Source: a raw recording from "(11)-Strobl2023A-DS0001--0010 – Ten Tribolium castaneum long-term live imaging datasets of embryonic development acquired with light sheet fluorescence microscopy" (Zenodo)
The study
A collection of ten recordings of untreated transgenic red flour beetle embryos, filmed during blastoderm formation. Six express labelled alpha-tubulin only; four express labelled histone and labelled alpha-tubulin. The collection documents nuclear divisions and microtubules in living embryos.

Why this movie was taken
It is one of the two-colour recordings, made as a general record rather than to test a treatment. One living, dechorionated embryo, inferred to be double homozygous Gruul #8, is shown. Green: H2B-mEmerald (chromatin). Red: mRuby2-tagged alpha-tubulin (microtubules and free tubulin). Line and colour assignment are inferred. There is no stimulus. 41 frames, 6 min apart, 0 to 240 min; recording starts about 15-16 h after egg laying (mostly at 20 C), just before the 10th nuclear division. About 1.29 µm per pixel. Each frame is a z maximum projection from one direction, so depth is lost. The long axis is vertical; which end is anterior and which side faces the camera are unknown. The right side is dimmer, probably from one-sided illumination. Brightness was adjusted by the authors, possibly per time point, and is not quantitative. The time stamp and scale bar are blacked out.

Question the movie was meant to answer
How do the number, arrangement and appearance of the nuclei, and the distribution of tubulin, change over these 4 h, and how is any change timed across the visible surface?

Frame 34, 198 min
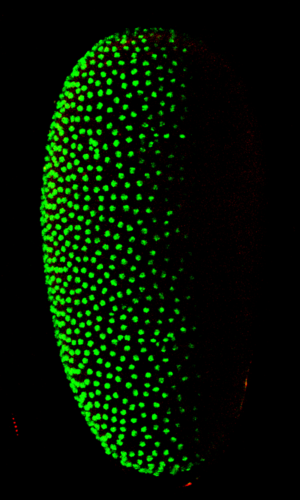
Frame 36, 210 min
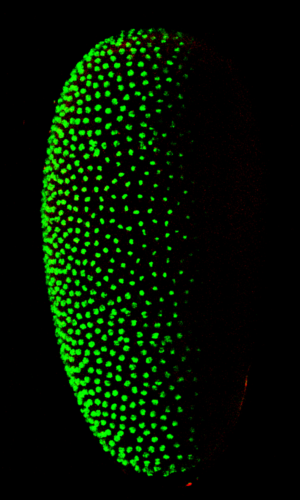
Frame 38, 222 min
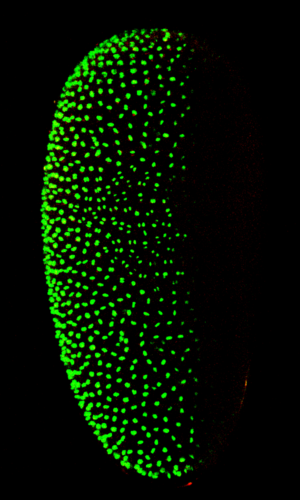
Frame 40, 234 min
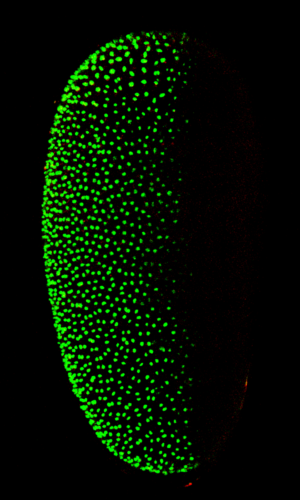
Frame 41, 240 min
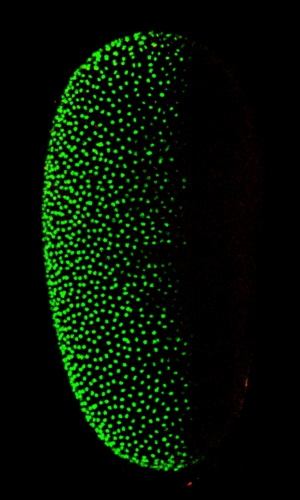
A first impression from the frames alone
Mitotic entry is also graded around the circumference, and the more sparsely nucleated face condenses first. Seen: at 204-210 min the nuclei that turn grainy, then small and bar-like, lie mainly toward the dim flank, where the array is looser. Nuclei at the same level near the bright margin are still large and lobed, and they compact by about 216-222 min. The notes describe timing only along the long axis. Established: in Drosophila, a higher local nuclear-to-cytoplasmic ratio lengthens late syncytial cycles. Inference: local nuclear density could set where the clock fires first, which would place the lead in the looser patch without a fixed axial organiser. Saturated display and edge-on overlap make margin nuclei look larger, but they mimic the bar-versus-lobed difference less easily.

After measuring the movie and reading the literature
Division wave runs partly around one beetle egg
In one of four flour beetle embryos, nuclei on the face of the egg near its middle divided about 4 to 5 minutes before those at the visible edge in two of four bands along the egg, but crowding of the nuclei does not convincingly explain it.

First, what could not be shown. Whether the lag around the egg is a property of the species needs other views and known orientation, which the dataset does not give. As a repeat test it fails: 0 of 3 other movies show it beyond the bias of a margin-mimicking control. The density cause is favoured in 1 of 4 movies.

Seen, in the main movie: the 12th division starts at mid-egg toward the face. At 222 min face nuclei are in anaphase while many margin nuclei are single, with areas of 7-9 against 16-18 px2. Direct counts put the margin 4.0 and 4.8 min behind in 2 of 4 bands, against a mimic bias of 0.3 min or less, and 0.2 and 1.3 min in the other two. Area timing also gives 2 of 4 bands, only one of them shared. Thus the lag is local. Maximum projection, clipping and foreshortening could have produced the weak lags in other movies, but do not reproduce the main one. Author brightness adjustment acts on whole frames, so it would not by itself separate places within one frame, though clipping may and was mimicked. The dim right strip does create a false lead and was excluded.

Density is not established as the cause. In main, rho with time is 0.21; holding the previous division constant, it is 0.27, -0.11, -0.09 and 0.55 in the four movies. DS0010 therefore supports it, finer grids also lean its way in three movies, and in main density takes up part of the angular slope. Counts per cell are small and density is confounded with viewing angle.

The order along the axis carries over from division 11 to 12 in 4 of 4 movies (rho 0.66-0.89). But this is mainly axial: within rows r is 0.22-0.39. Shifted maps reach 0.67-0.76 in two movies, two embryos predict each other about as well as themselves, and division 10 does not predict division 11 (0.15, 0.25). It therefore does not explain the lag around the egg. DS0008 leads at the bottom, DS0009 at the top, DS0010 near the bottom, and main in the middle; since orientation is unknown, three of the four could share one leading end.

Drosophila waves from the poles are known, as is density-dependent cycle length in a cricket. The source names division waves without, in the passages read, mapping them. What remains new is one embryo with a mid-axis, one-sided start, possibly atypical, in searches limited to open papers. Mechanism is untested.

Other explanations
1) Local density (first reader), about 20%. Against: non-overlapping cells give rho(T12, density) 0.21 in main, and with division-11 time held constant 0.27, -0.11, -0.09 in main, DS0008, DS0009; cycle length against density 0.18, 0.07, -0.15; an equally loose cell lower in main (6.1) divides at 230.3 against 220.4-220.6 min (small counts). For: DS0010 gives 0.66, still 0.55 with division 11 held constant, and 0.44 for cycle length; finer overlapping grids give rho 0.09, 0.31, 0.40, 0.67 in main, DS0008, DS0009, DS0010; in main, adding density cut the angular slope from -6.6 to -2.7 min per 90 degrees although R2 rose only from 0.91 to 0.92; the leading face is looser than the margin at its level. Density and angle are confounded in one view. So 1 of 4 movies speaks for it. 2) Saturation, overlap and foreshortening: about 5% for the main lag, but enough for the small lags elsewhere. 3) Light-side delay: about 5%; it should act in all bands and movies and does not, though the lighting is inferred. 4) Dorsal-ventral timing: about 5%; not testable without orientation.

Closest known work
Nearest: PMC3813724 (opened, passages), Drosophila mitotic wavefronts from both poles along the long axis that need not start together. Same kind of wave; left as new is a mid-axis start with a local lag around the egg, in one Tribolium embryo. PMC9259616 (opened, passages): cricket cycle length rises with local density; here seen at best in 1 of 4 embryos. PMC3616919 (opened, passages): Drosophila waves from both poles, longest cycles mid-embryo; the main movie leads mid-embryo. PMC12705995 (opened, passages): one Tribolium embryo with an atypical proliferation pattern in the 12th wave, so an atypical embryo is possible here. PMC10602009 (opened, passages): source, names the waves. PMC6047830 (opened, passages): nothing on division timing in those returned.

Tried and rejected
My first version said the timing around the egg follows the previous division and is embryo-specific; the row-centred, shifted-map and cross-embryo tests do not support that, and it is withdrawn. It also left out the grid density correlations that favour density (0.31-0.67 in three movies), and counted weak repeats in 2 of 3 movies that the mimic control does not support. Timing including the dim right strip gave theta slopes in all movies and density correlations of 0.5-0.8 in divisions 11 and 12: rejected as missed dim nuclei. Area timing in DS0009 and at division 11 is too imprecise in many bands. Main division 10 gives +4.7 and +3.2 min in the upper bands, but green is weak then. Density at division 10 is too sparse to test.

